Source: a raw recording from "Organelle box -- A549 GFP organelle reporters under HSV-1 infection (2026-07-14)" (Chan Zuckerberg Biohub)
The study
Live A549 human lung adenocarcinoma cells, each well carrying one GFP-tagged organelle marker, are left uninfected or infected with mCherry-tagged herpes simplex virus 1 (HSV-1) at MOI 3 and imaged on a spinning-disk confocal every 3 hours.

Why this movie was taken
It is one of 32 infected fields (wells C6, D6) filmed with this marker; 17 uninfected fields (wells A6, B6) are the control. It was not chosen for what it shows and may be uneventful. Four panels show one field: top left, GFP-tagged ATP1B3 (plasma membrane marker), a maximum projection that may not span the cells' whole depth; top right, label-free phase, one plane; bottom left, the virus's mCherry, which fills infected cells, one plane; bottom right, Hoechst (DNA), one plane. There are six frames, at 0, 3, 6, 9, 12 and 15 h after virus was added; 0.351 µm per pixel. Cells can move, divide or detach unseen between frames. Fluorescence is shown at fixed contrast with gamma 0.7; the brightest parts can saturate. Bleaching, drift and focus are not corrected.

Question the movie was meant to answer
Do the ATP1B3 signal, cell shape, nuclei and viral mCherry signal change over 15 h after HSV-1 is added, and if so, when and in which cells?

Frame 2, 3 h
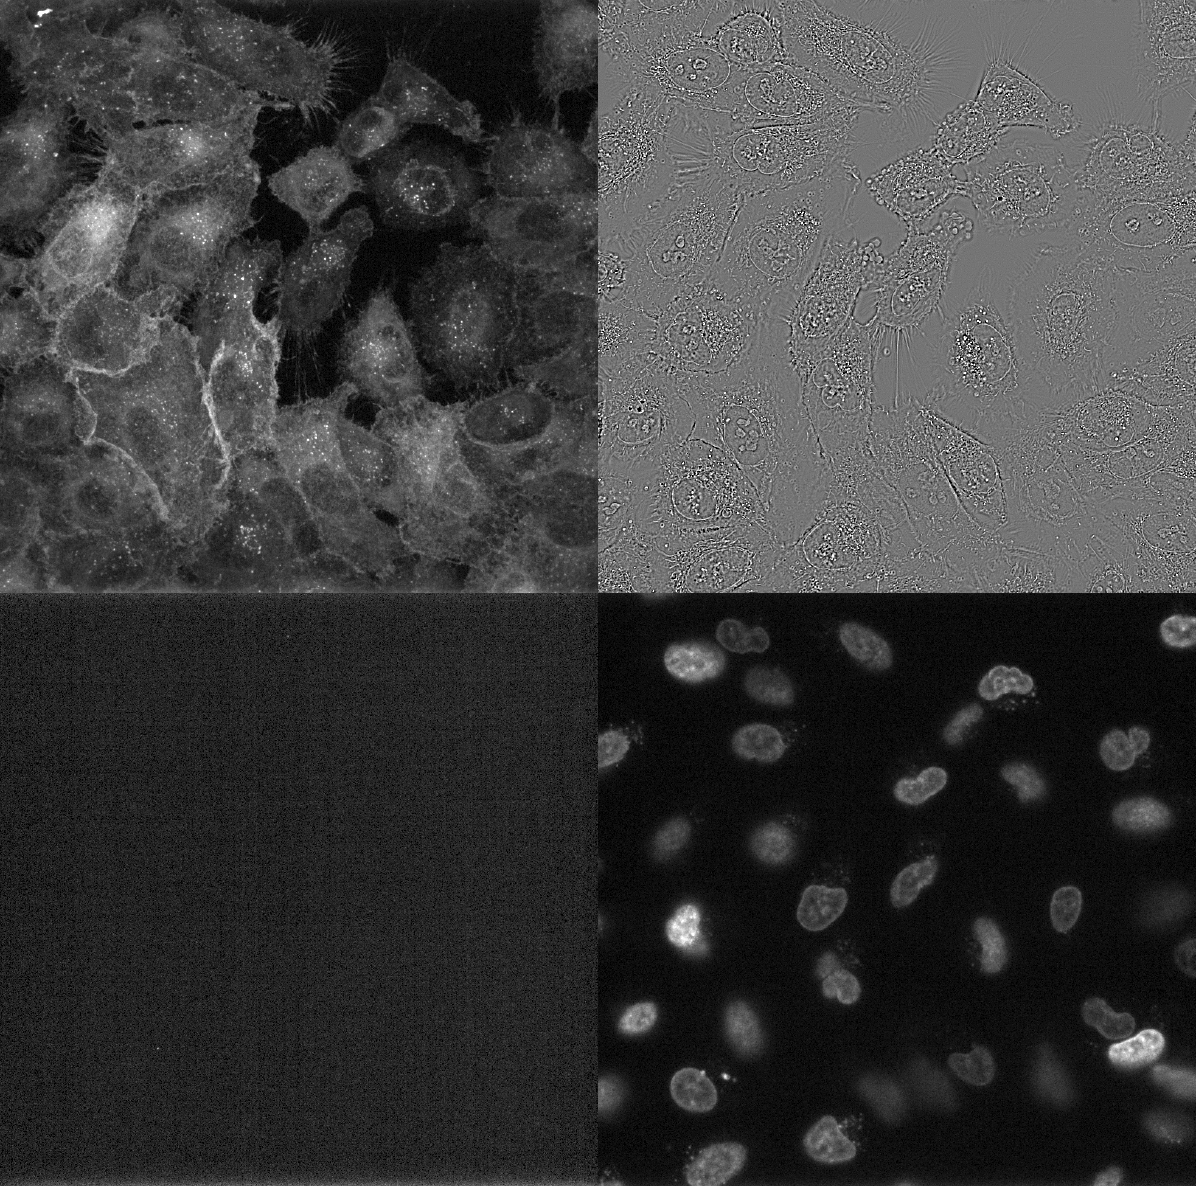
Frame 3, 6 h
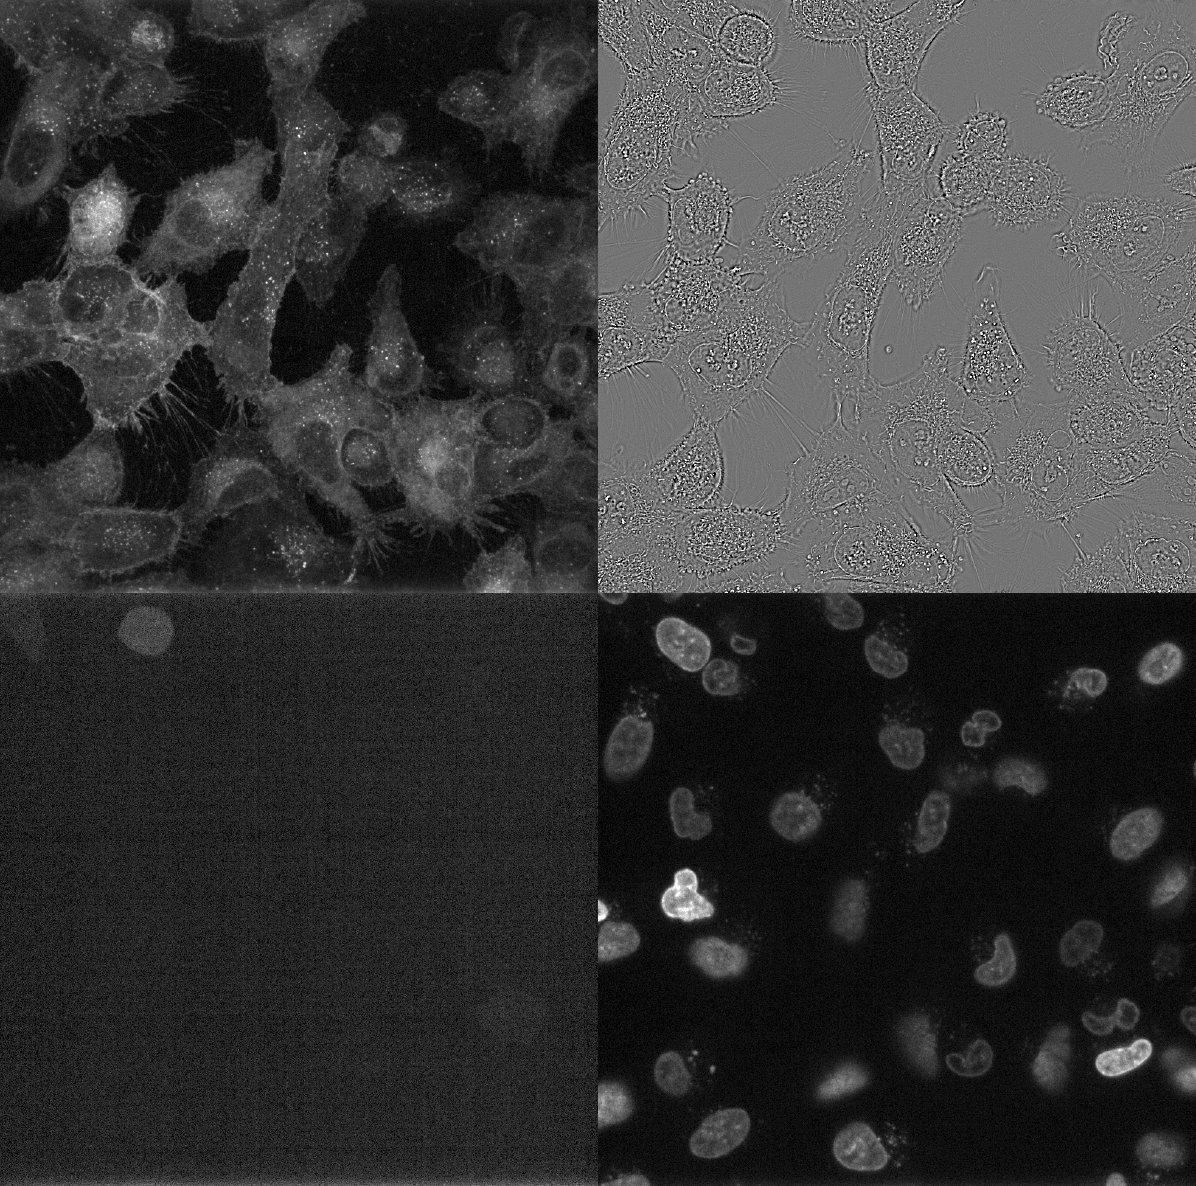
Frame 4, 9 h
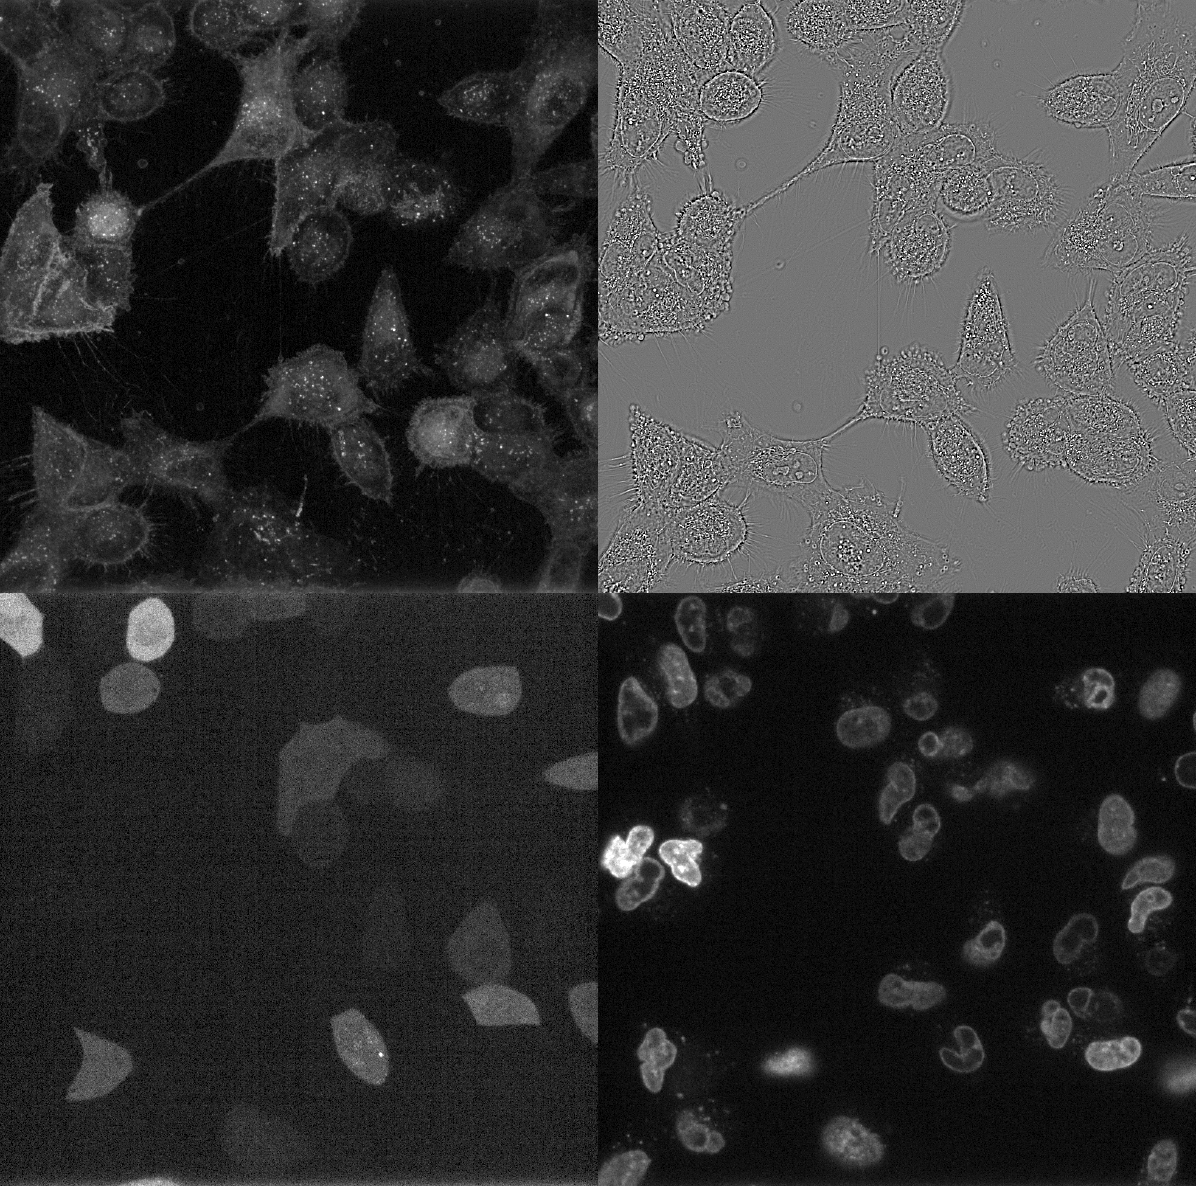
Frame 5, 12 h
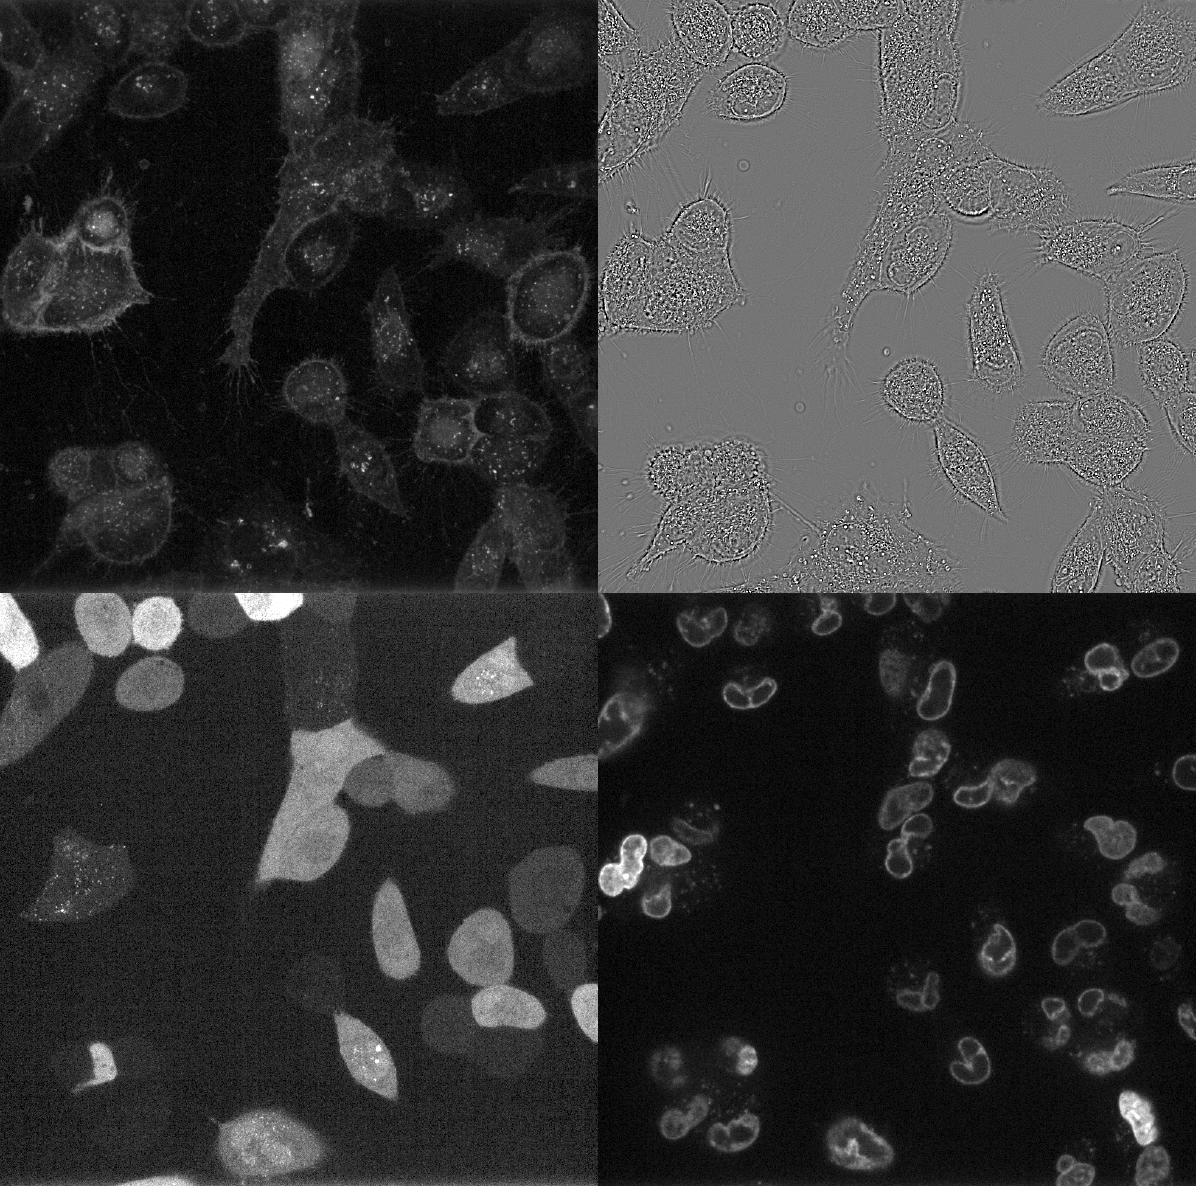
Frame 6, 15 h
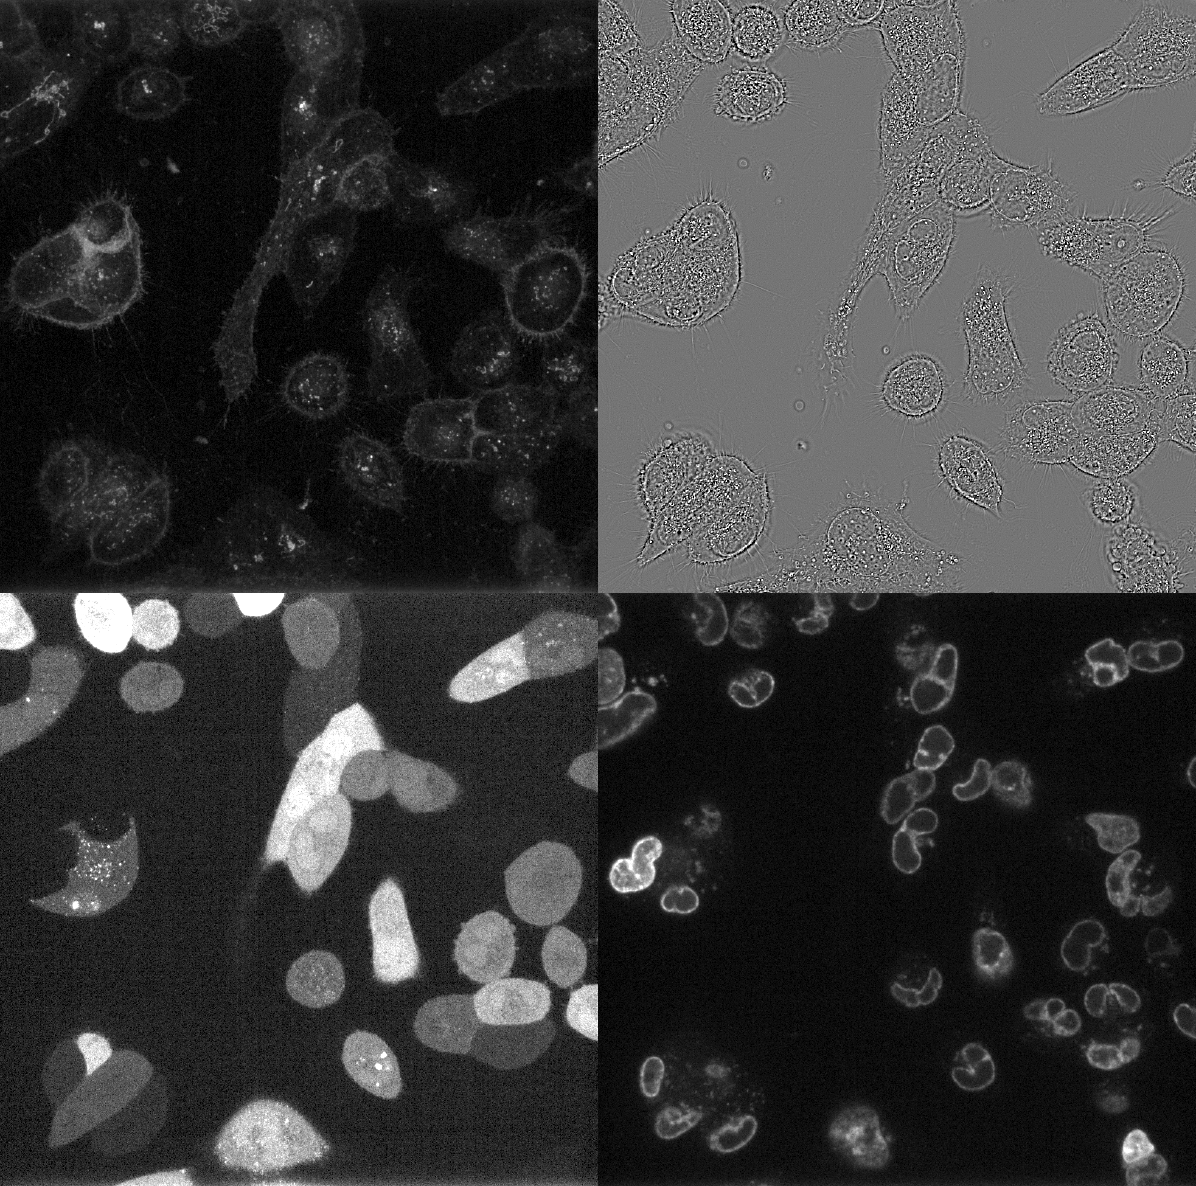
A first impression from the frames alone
Cells round or compact before viral mCherry becomes detectable. Seen: the first reporter-positive cell is already round at 3 h and mCherry-positive only at 6 h. The central round cell and the lower-left group compact while barely positive or negative, then brighten. The sheet also splits into islands by 6 h while almost every cell is dark. The notes report that uninfected sheets close their gaps over the same hours. Inference: incoming virion proteins or immediate-early products may weaken adhesion or raise contractility before the reporter matures. Alternatively, already rounded cells may express earlier, or soluble signals may act on neighbours. Rounding also thickens a cell and makes mCherry easier to detect in one plane, but that cannot explain shape change in dark cells.

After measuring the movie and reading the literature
Infected cells change before reporter is visible
In four of four herpes-infected fields the lung-cell sheet opened by 6 h while only 17 of 131 nuclei showed viral red fluorescence, and half of the measurable dark nuclei already looked altered, so the red reporter probably becomes visible late; the cause is untested and rounding of single cells before it was clear in only a few.

What cannot be tested comes first: there is no viral-antigen stain, inactivated virus or confirmed mock stock, so cause is open; and cell outlines were not segmented, so rounding was judged by eye or by a phase-texture proxy.

At the level of the sheet the observation holds. Phase cover fell in 4 of 4 infected fields, in the main one from 0.88 at 3 h to 0.79 at 6 h and 0.59 at 15 h, and rose in 2 of 2 uninfected fields. At 6 h only 17 of 131 nuclei in infected fields were mCherry-positive; by 15 h, 105 of 125. 

At the level of single cells it is weaker. Of the three named examples, the upper-left cell fits: domed at 3 h with at most marginal mCherry, bright at 6 h. The central cell was spread and dark at 9 h, then round and already positive at 12 h, so the order is unresolved. The lower-left group is partly consistent. Of seven tracked early events only one was a clear dome.

The best sign is nuclear. At 6 h, 45 of 90 dark nuclei in infected fields were hollow against 7 of 55 in controls; 17 of 90 cells were both hollow and thick-looking against none of 55, although none of 24 in D6_5. Hollow nuclei were commoner in cells about to turn positive: 4 of 7 versus 15 of 56 from 3 h, and 15 of 20 versus 14 of 30 from 6 h (p about .01 each, uncorrected). Against this, nothing predicted from 9 h on, texture predicted only from 3 h, area never did, many hollow nuclei stayed dark, and one control field reached 10 of 35 hollow at 15 h.

My reading, about 65% likely, is that roughly half the dark cells measured at 6 h are already infected and the reporter is simply late. Equating hollow Hoechst with replication compartments is an inference from Vero cells, where chromatin margination follows compartment growth after about 4 h. Tegument or immediate-early effects, or signals and pulling from neighbours, remain possible: half of the dark nuclei look normal while the whole sheet opens.

Could processing create this? GFP is a partial-depth projection that dims, so it was not used for the counts. mCherry and Hoechst are single planes: a thin or out-of-plane cell can look dark and its nucleus less hollow. Adjusting for sharpness kept the nuclear result, but cannot fully exclude focus. Phase cover does not depend on either. Frames 3 h apart limit order and tracking.

HSV-1 shape change with a reporter virus is known in HeLa. What is left is a count for this A549 reporter system, and a practical warning: in these four fields, mCherry-negative does not mean uninfected-looking. No source paper comes with the record.

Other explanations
1. Soluble factor, stock component or mechanical pull from infected neighbours, about 15%: for - the sheet opens when 17/131 nuclei are positive, half the dark nuclei look normal, and texture does not single out future positives after 6 h (8/20 vs 8/30); uninfected wells are not stated to be mock-stock treated. Against - hollow dark nuclei and later positivity of 105/125. Untested.
2. Virion-tegument or immediate-early effect ahead of viral DNA replication (first reader's main inference), about 12% as main cause: for - thick dark cells at 3 h (24/106 vs 3/51), one clear dome. Against - 28/106 dark nuclei are already hollow at 3 h, which if due to replication compartments means a later stage. No inhibitor, UV-virus or IE stain. It can also coexist with reporter lag.
3. Already thick or rounded cells express earlier, about 5%: for - 5/7 vs 13/56 at 3 h; direction cannot be read from 3 h frames. Against - excess over control appears after 0 h (10/97 vs 10/46 at 0 h).
4. Imaging artefact, about 3%: single planes of mCherry and Hoechst miss thin or out-of-plane cells and blur reduces hollowness; sharpness adjustment left the hollow result but cannot fully remove it. Cannot explain falling phase cover.

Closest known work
PMC6249643 (opened in excerpts), nearest: live label-free imaging of HSV-1-GFP (CMV promoter, MOI 10) in HeLa, CPE from 8-10 h, refractive-index gradient up by 16 h. Same: timed HSV-1 shape change in live cells with a reporter virus. Differs: cells; passages read do not order shape change against reporter onset per cell. What is left as new: only the count of A549 cells altered before visible mCherry in this reporter system.
PMC6832731 (opened in excerpts): ICP4 compartments enlarge with chromatin margination after about 4 h in Vero. Same nuclear sign; differs in having no cell shape or reporter-order measure.
PMC5676043 (opened in excerpts): tracked H1299 lung cells with HSV-1-CFP; cell cycle, velocity and density at infection predict viral expression. Differs: predictors at infection, not early cytopathic change.
PMC2882321 (opened in excerpts): ICP0 moves to cytoplasm 2-4 h after cycloheximide release and, by its title, dismantles microtubules; possible mechanism only.
PMC8500954 (opened in excerpts): HSV-1 raises active RhoA and stress fibres at 12 h in trabecular meshwork cells; possible contractility mechanism, later, other cells.
PMC10385634 (abstract only): ICP4-linked Rap1b activation early in infection; lead only.

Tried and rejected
GFP cover: rejected as main measure because the marker dims and 0 h background crosses the threshold. Pixel mCherry area: rejected, shading drift of about 2 grey gave 14% false area in C6_0 at 3 h; replaced by per-nucleus values with an in-frame reference. Threshold 3: rejected, up to 14/41 false positives in controls; at 5, 0-2 per frame; at 8, none. Nuclear solidity: no clear lead, and control A6_5 also has many irregular nuclei. Voronoi area: no significant lead. Reader's generalisation to all cells: rejected, 1 of 3 named examples clearly fits, 1 is unresolved, 1 partly fits. Unadjusted 3-6 h AUCs of .80-.81 fell to .72-.74 after field and sharpness adjustment. In the unadjusted tests, cells with more free space around them at 12 h were less likely to turn positive by 15 h (p .003-.03); not pursued. Sharpness itself differed at 9 and 12 h in opposite directions (p .01-.03), a warning about focus. Tracking at 25 vs 35 px gave similar results. Raw 3D stacks were not available.

